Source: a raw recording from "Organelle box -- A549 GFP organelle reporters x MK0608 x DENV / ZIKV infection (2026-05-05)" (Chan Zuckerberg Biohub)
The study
Live human A549 lung adenocarcinoma cells carrying one GFP organelle marker and one mCherry virus reporter were filmed in 3D, with or without dengue or Zika virus, and with the antiviral MK-0608 (blocks viral genome replication) or DMSO vehicle.

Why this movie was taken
It is one field of well G3, an uninfected control given 30 µM MK-0608; other wells with this marker were uninfected with DMSO or Zika-infected with DMSO. Top left: GFP-G3BP1, a marker for stress granules. Top right: label-free phase, one plane. Bottom left: mCherry pAL17, a Zika translocation sensor; from general knowledge, not the record, such sensors sit in the endoplasmic reticulum and move to the nucleus when cut by the viral protease. Bottom right: merge, GFP green, mCherry magenta. Spinning-disk confocal, 0.353 µm per pixel. Only four frames, at 0, 6, 12 and 18 h after the first, so cells may move, divide or detach unseen. GFP is a maximum projection that may not span the cells' depth; fluorescence is shown at gamma 0.7 with fixed contrast and can saturate. Bleaching, drift and focus are uncorrected. Fields of a well may overlap. The time of drug addition is not stated.

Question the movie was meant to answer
Without virus but with MK-0608, how are G3BP1 and the sensor distributed in the cells, and do they or the cells change over 18 h?

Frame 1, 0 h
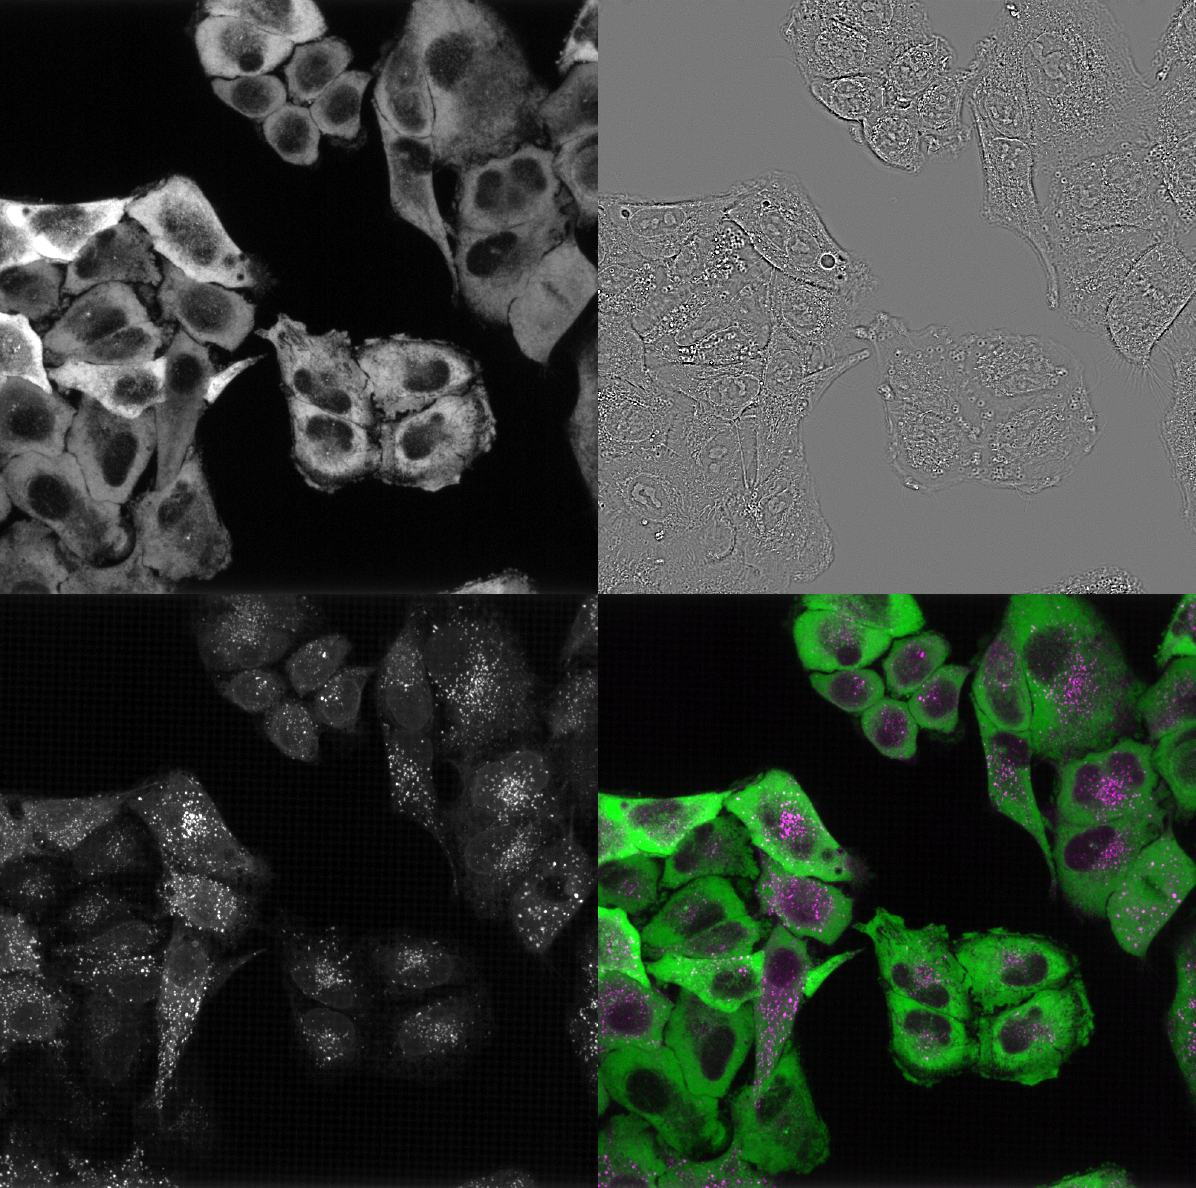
These A549 cells, an epithelial lung cancer line, grow as flat, cohesive islands with cell-free gaps between them. They carry G3BP1, an RNA-binding protein that normally stays dispersed in the cytoplasm. When stress stalls translation, released mRNA drives G3BP1 to condense into stress granules. The viral sensor is expected to sit on the endoplasmic reticulum until a flavivirus protease frees its reporter to enter the nucleus. MK-0608, a nucleoside analogue, targets viral RNA synthesis. With no virus here, the field tests whether the drug alone stresses the cells or disturbs either reporter.

The cells look largely unstressed now. G3BP1 fills the cytoplasm smoothly and leaves nuclei dark; the few small specks do not amount to widespread stress granules. Its level varies greatly between neighbours, probably through unequal reporter expression. The sensor forms puncta, often clustered beside the nucleus, rather than a clear reticulum; some may be endosomes or lysosomes holding acid-resistant mCherry. Several nuclei carry faint sensor haze, a baseline that cannot reflect viral cleavage. One cell at the edge of the right-hand island lacks a dark nucleus, has a central bar and fine retraction fibres, and is probably in metaphase, suggesting that cells still enter division.

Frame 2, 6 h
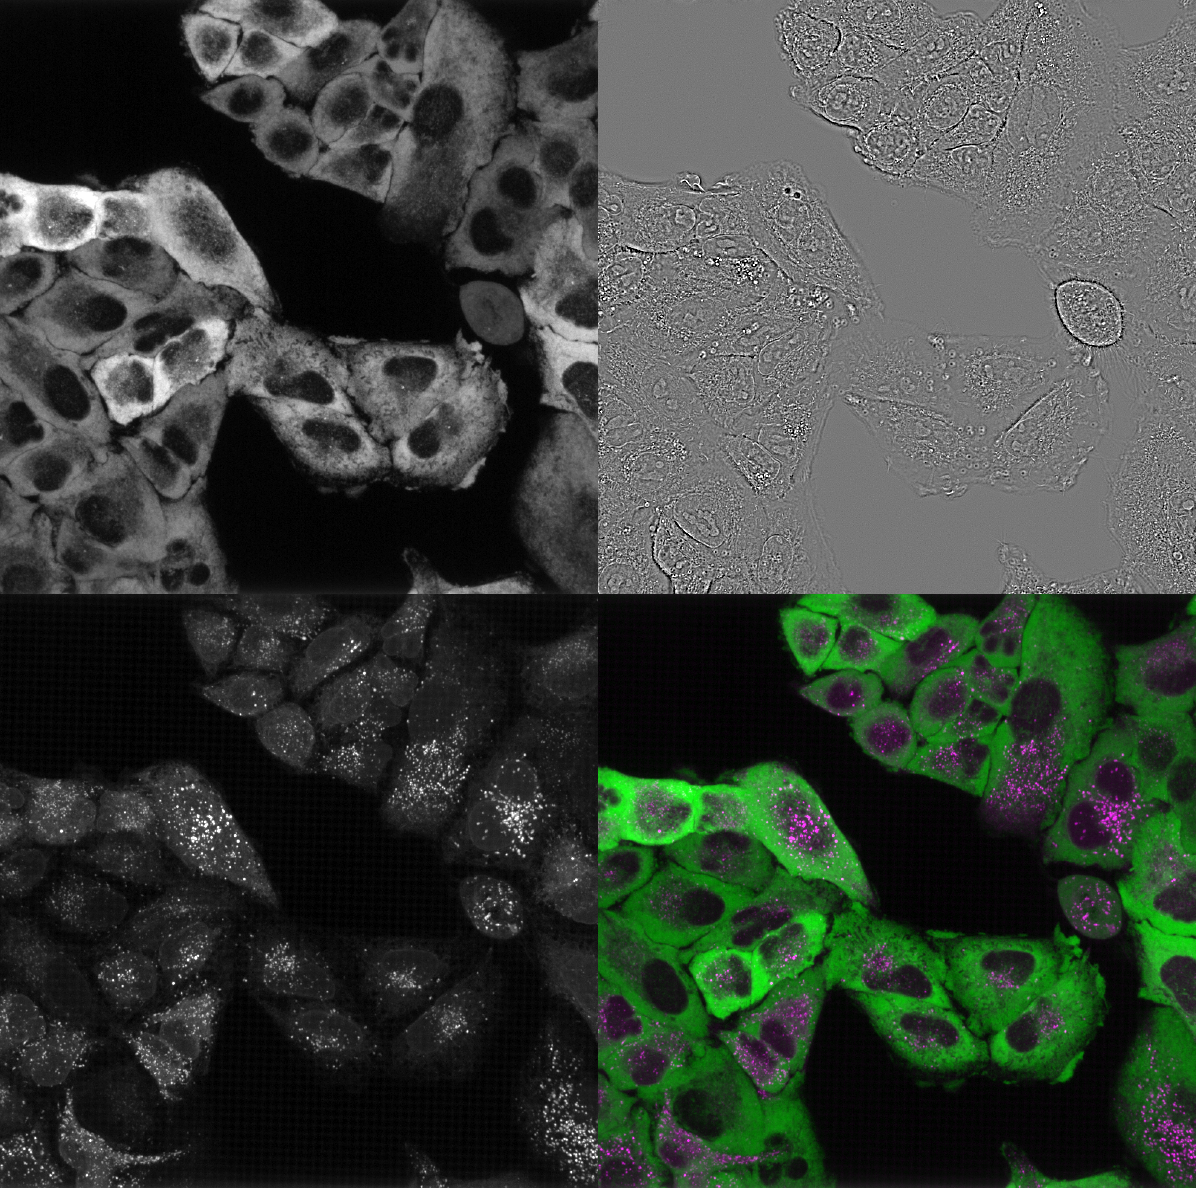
The cells are moving, spreading into open space and probably dividing, without showing a stress response. Cell cover has risen from about 55% to 63% of the field. The four-cell island has flattened and now touches the left-hand island, and the upper cluster has closed up against the large cell beside it. That large cell now reaches into the gap, with its sensor puncta clustered between the nucleus and the advancing edge.

In the upper cluster, two small cells with equally strong G3BP1 now sit where one larger strong cell lay, and a similar matched pair has appeared in the left-hand island; division is likely, although neighbours could have moved in. An oval, rounded cell at the edge of the right-hand island has G3BP1 throughout and sensor puncta ringing a central clear zone, as expected once the nuclear envelope breaks down and the spindle pushes organelles aside; early detachment is the alternative. The earlier metaphase candidate's fate is unclear. A few cells in the upper and lower-left islands have several dark compartments in the G3BP1 projection, but phase or sensor rims often trace fewer, smoother nuclei there, so cytoplasm lying over the nucleus probably creates part of this lobing.

G3BP1 remains smooth and cytoplasmic, so MK-0608 has not triggered widespread stress granules. The sensor remains punctate with faint nuclear haze, with no general shift into nuclei.

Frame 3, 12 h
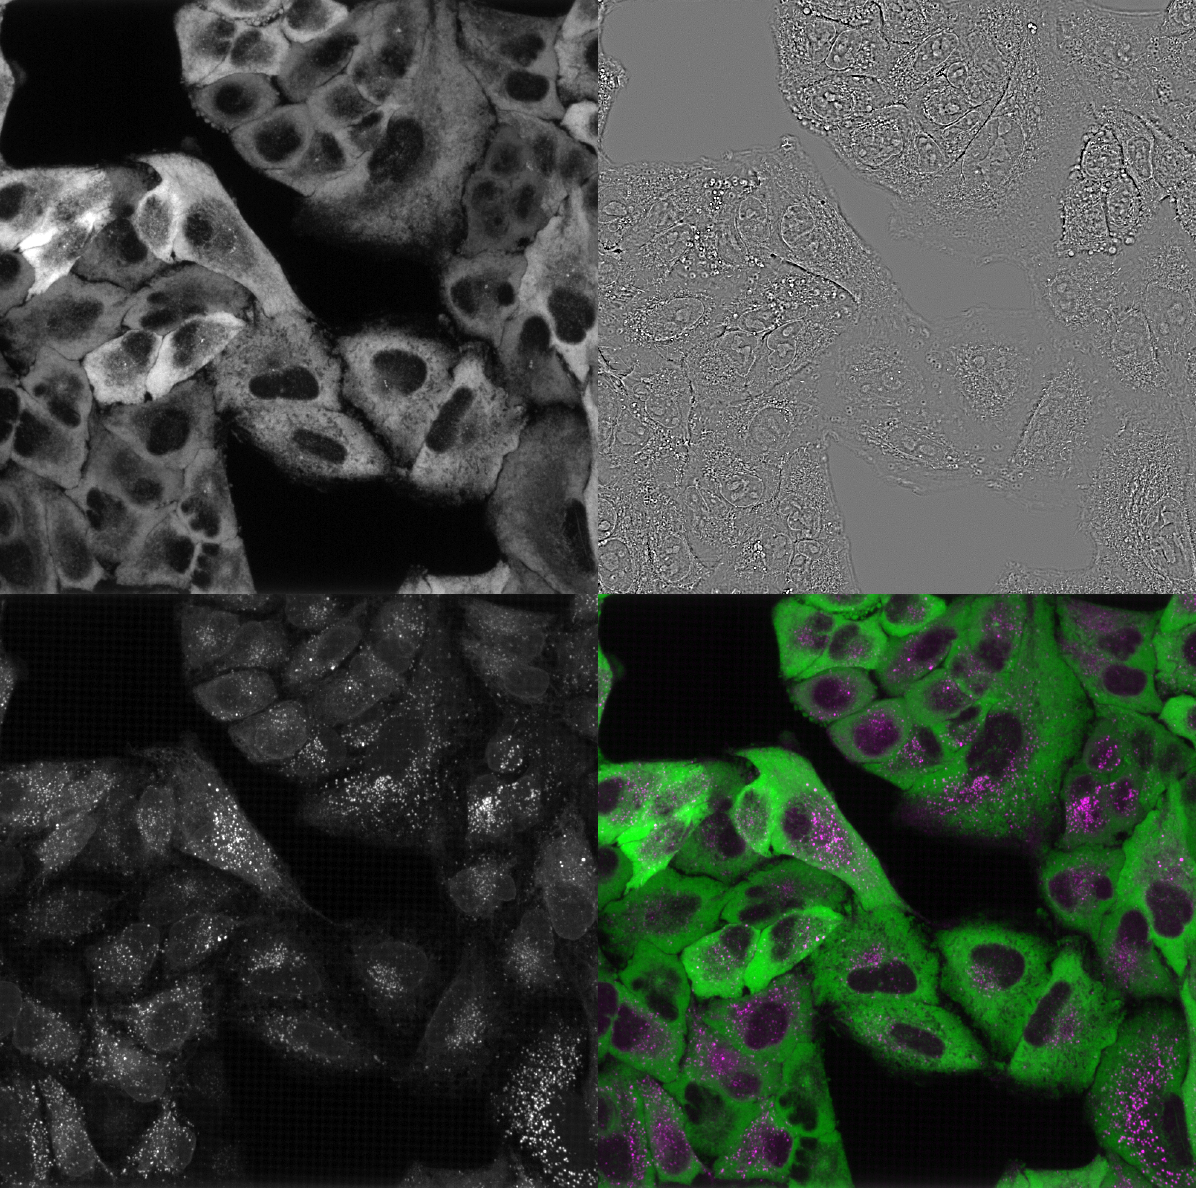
The islands are still closing the gaps by spreading and migrating, and cells now cover about 73% of the field. The large cell of the upper cluster has fanned a broad, thin lamella over open space; its nucleus has moved forward, with sensor puncta still ahead of it. The four-cell island has spread further and now appears to bridge the left- and right-hand islands.

The rounded cell is gone. Two flat neighbours now occupy its place, each with a compact sensor cluster beside the nucleus, so it may have divided into two and respread; immigration of either cell is possible. One of them has a small dark compartment beside its main nucleus, either a lobe or a small extra nucleus. Above, the sensor-rich binucleate cell has given way to a compact, taller group of about three bodies with separate sensor clusters, probably a division, though contraction is possible. In the lower-left island, phase outlines show separate small nuclei in one edge cell, so some irregularity is real. Uninfected cells given DMSO also have lobed and divided nuclei, which gives no reason to blame MK-0608.

G3BP1 stays dispersed, and the sensor stays punctate without a general nuclear shift.

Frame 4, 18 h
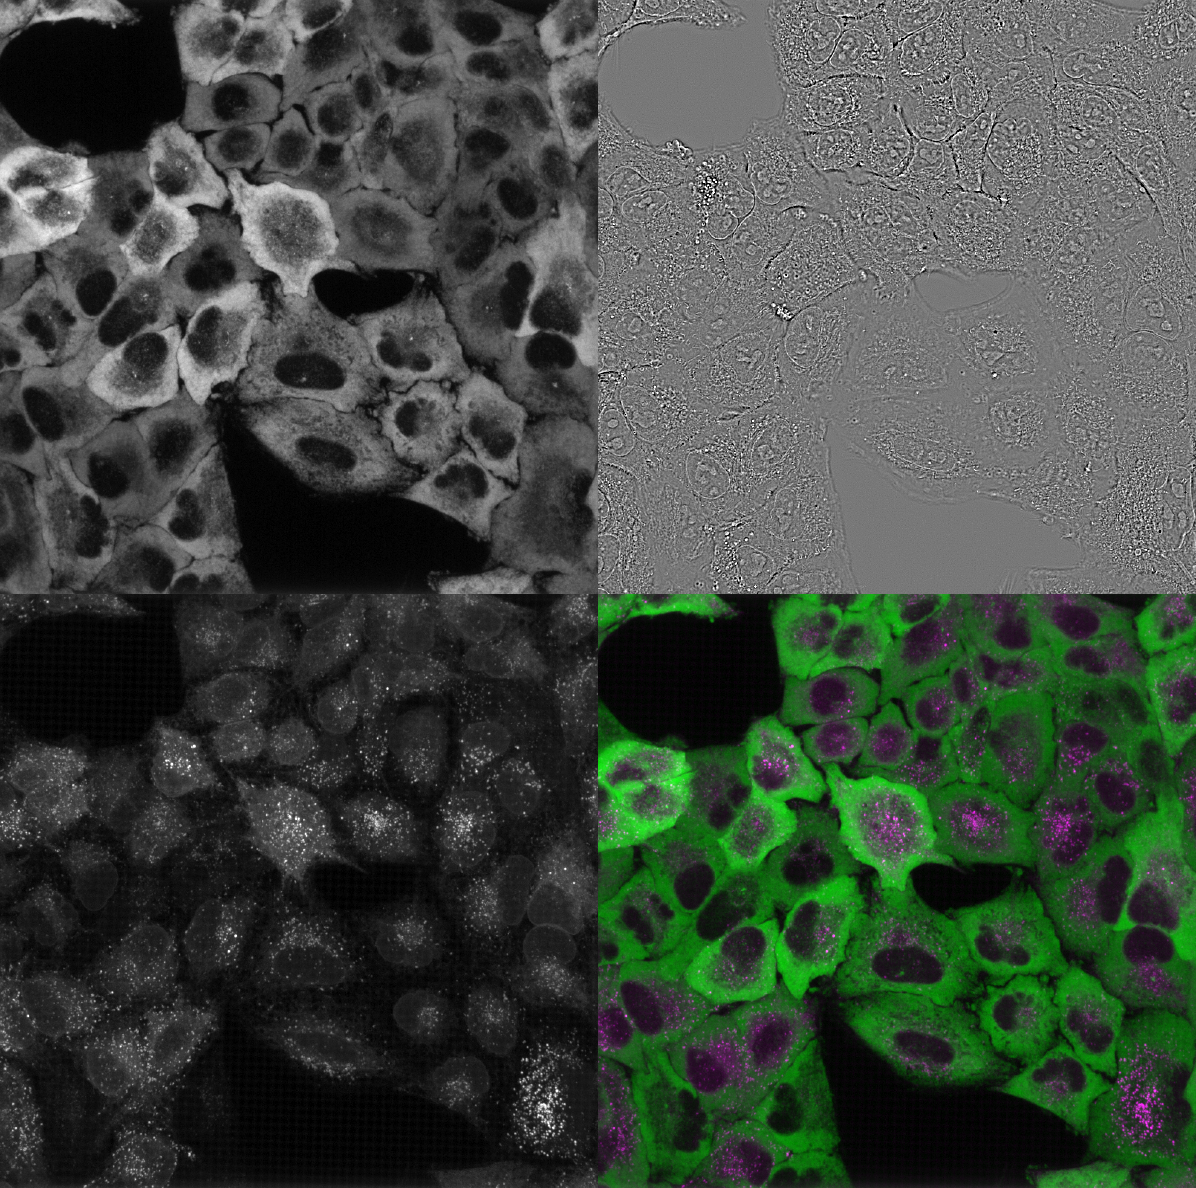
The islands have nearly merged, with cells covering about 79% of the field: the upper cluster and left-hand island now meet, reducing the gap between them to a small lens-shaped opening. The broad lamella has gone as its leading edge met neighbours. Two mid-sized cells with similar G3BP1 now lie where the large cell was, so it may have divided, although its own fate is unclear. The elongated cell of the left-hand island is compact, with spiky edges and G3BP1 signal over its nucleus, probably because it has contracted and thickened.

Proliferation is now clearer. The two right-hand cells of the former four-cell island have apparently given way to four smaller cells with the same mottled G3BP1, suggesting that both divided, although immigration is possible. Their nuclei look lobed in G3BP1, yet the sensor's nuclear haze and rim trace one rounded or bean-shaped nucleus per cell, so the lobes partly reflect cytoplasm over the nucleus.

G3BP1 remains dispersed with only small specks, and the sensor remains punctate with faint nuclear haze and rims. Across 18 h, these drug-exposed cells migrate and probably divide without widespread stress granules or a general sensor shift. Uninfected DMSO fields close their gaps to a similar extent and look alike in both reporters, so no gross drug effect is evident; subtler ones would need more fields.

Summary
Uninfected A549 cells behave as a cohesive epithelium that spreads, migrates and probably divides until its islands nearly merge; cell cover rises from about 55% to 79% of the field. At 0 h the islands are separated by wide gaps. By 6 h the four-cell island touches its left-hand neighbour, and by 12 h a large cell of the upper cluster has extended a broad lamella. By 18 h the gap between the upper and left-hand islands is a small lens, although open space remains elsewhere.

Division is inferred from a metaphase-like cell (0 h), a rounded cell without a dark nucleus and new matched pairs (6 h), two flat cells in the rounded cell's place (12 h), and four smaller cells apparently replacing two (18 h). Six-hour intervals leave parentage uncertain.

G3BP1, which condenses with mRNA when stress stalls translation, stays dispersed in the cytoplasm. The sensor, which should release its reporter to the nucleus only after viral cleavage, as in a related ER-anchored reporter (PMC9640912), stays punctate, often beside nuclei, with faint nuclear haze and rims. Its puncta may be lysosomes, where mCherry resists acid and proteases (PMC10085801), or endosomes, rather than endoplasmic reticulum.

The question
The movie largely answers this. All four frames show smooth cytoplasmic G3BP1 with only small specks (about 27–41 strong ones per frame) and mostly punctate sensor, with nuclear haze 1.1–1.4 times the cytoplasmic background. Two uninfected DMSO fields give 20–54 specks and ratios of 1.3–1.4. A Zika-infected DMSO field shows that both readouts can respond: strong granules rise from 48 to 436 and the nuclear ratio from 1.5 to 4.1. Sensor puncta occupy less of the cell area over time (9.2% to 6.7%), but DMSO fields lose a similar or larger share, so bleaching or dilution by growth is more likely than a drug effect. The cells do change: they close gaps throughout and probably divide. Cover rises similarly with DMSO (42% to 67% and 57% to 84%), so 30 µM MK-0608 does not stop migration or cause widespread death here.

Brief stress granules between frames, or granules dissolved before filming, would be missed. Drug timing is unknown and each condition here is one well, so subtler effects on growth or nuclei cannot be judged. Uninfected cells also cannot show whether the drug blocks virus.

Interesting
1. Many nuclei look lobed or accompanied by small dark compartments in the G3BP1 projection, especially in the lower-left island (6–12 h) and the four smaller cells (18 h). Sensor rims and phase often trace a smoother single nucleus, so overlying cytoplasm explains part of it; some nuclei are truly divided. DMSO fields show lobed nuclei too, which favours ordinary A549 irregularity over the drug. Filming a DNA dye in 3D every few minutes, with and without drug, would separate shape from projection and count mitotic errors.

2. In the large migrating cell, sensor puncta lie between the nucleus and the advancing edge (6–12 h), suggesting front–rear polarity of endosomes, lysosomes or other membranes. Confidence is moderate, from one cell. Lysosome, Golgi and centrosome markers, plus microtubule disruption, would test this.

3. G3BP1 level differs severalfold in appearance between neighbours, and bright G3BP1 does not always accompany bright sensor. Reporter expression probably varies independently, though cell thickness contributes. Because excess G3BP1 alone can drive stress granules in other work (PMC13036192), this could bias stress readouts, yet even the brightest cells here stay largely granule-free. Arsenite treatment, with granules scored against G3BP1 level in each cell, would test that.

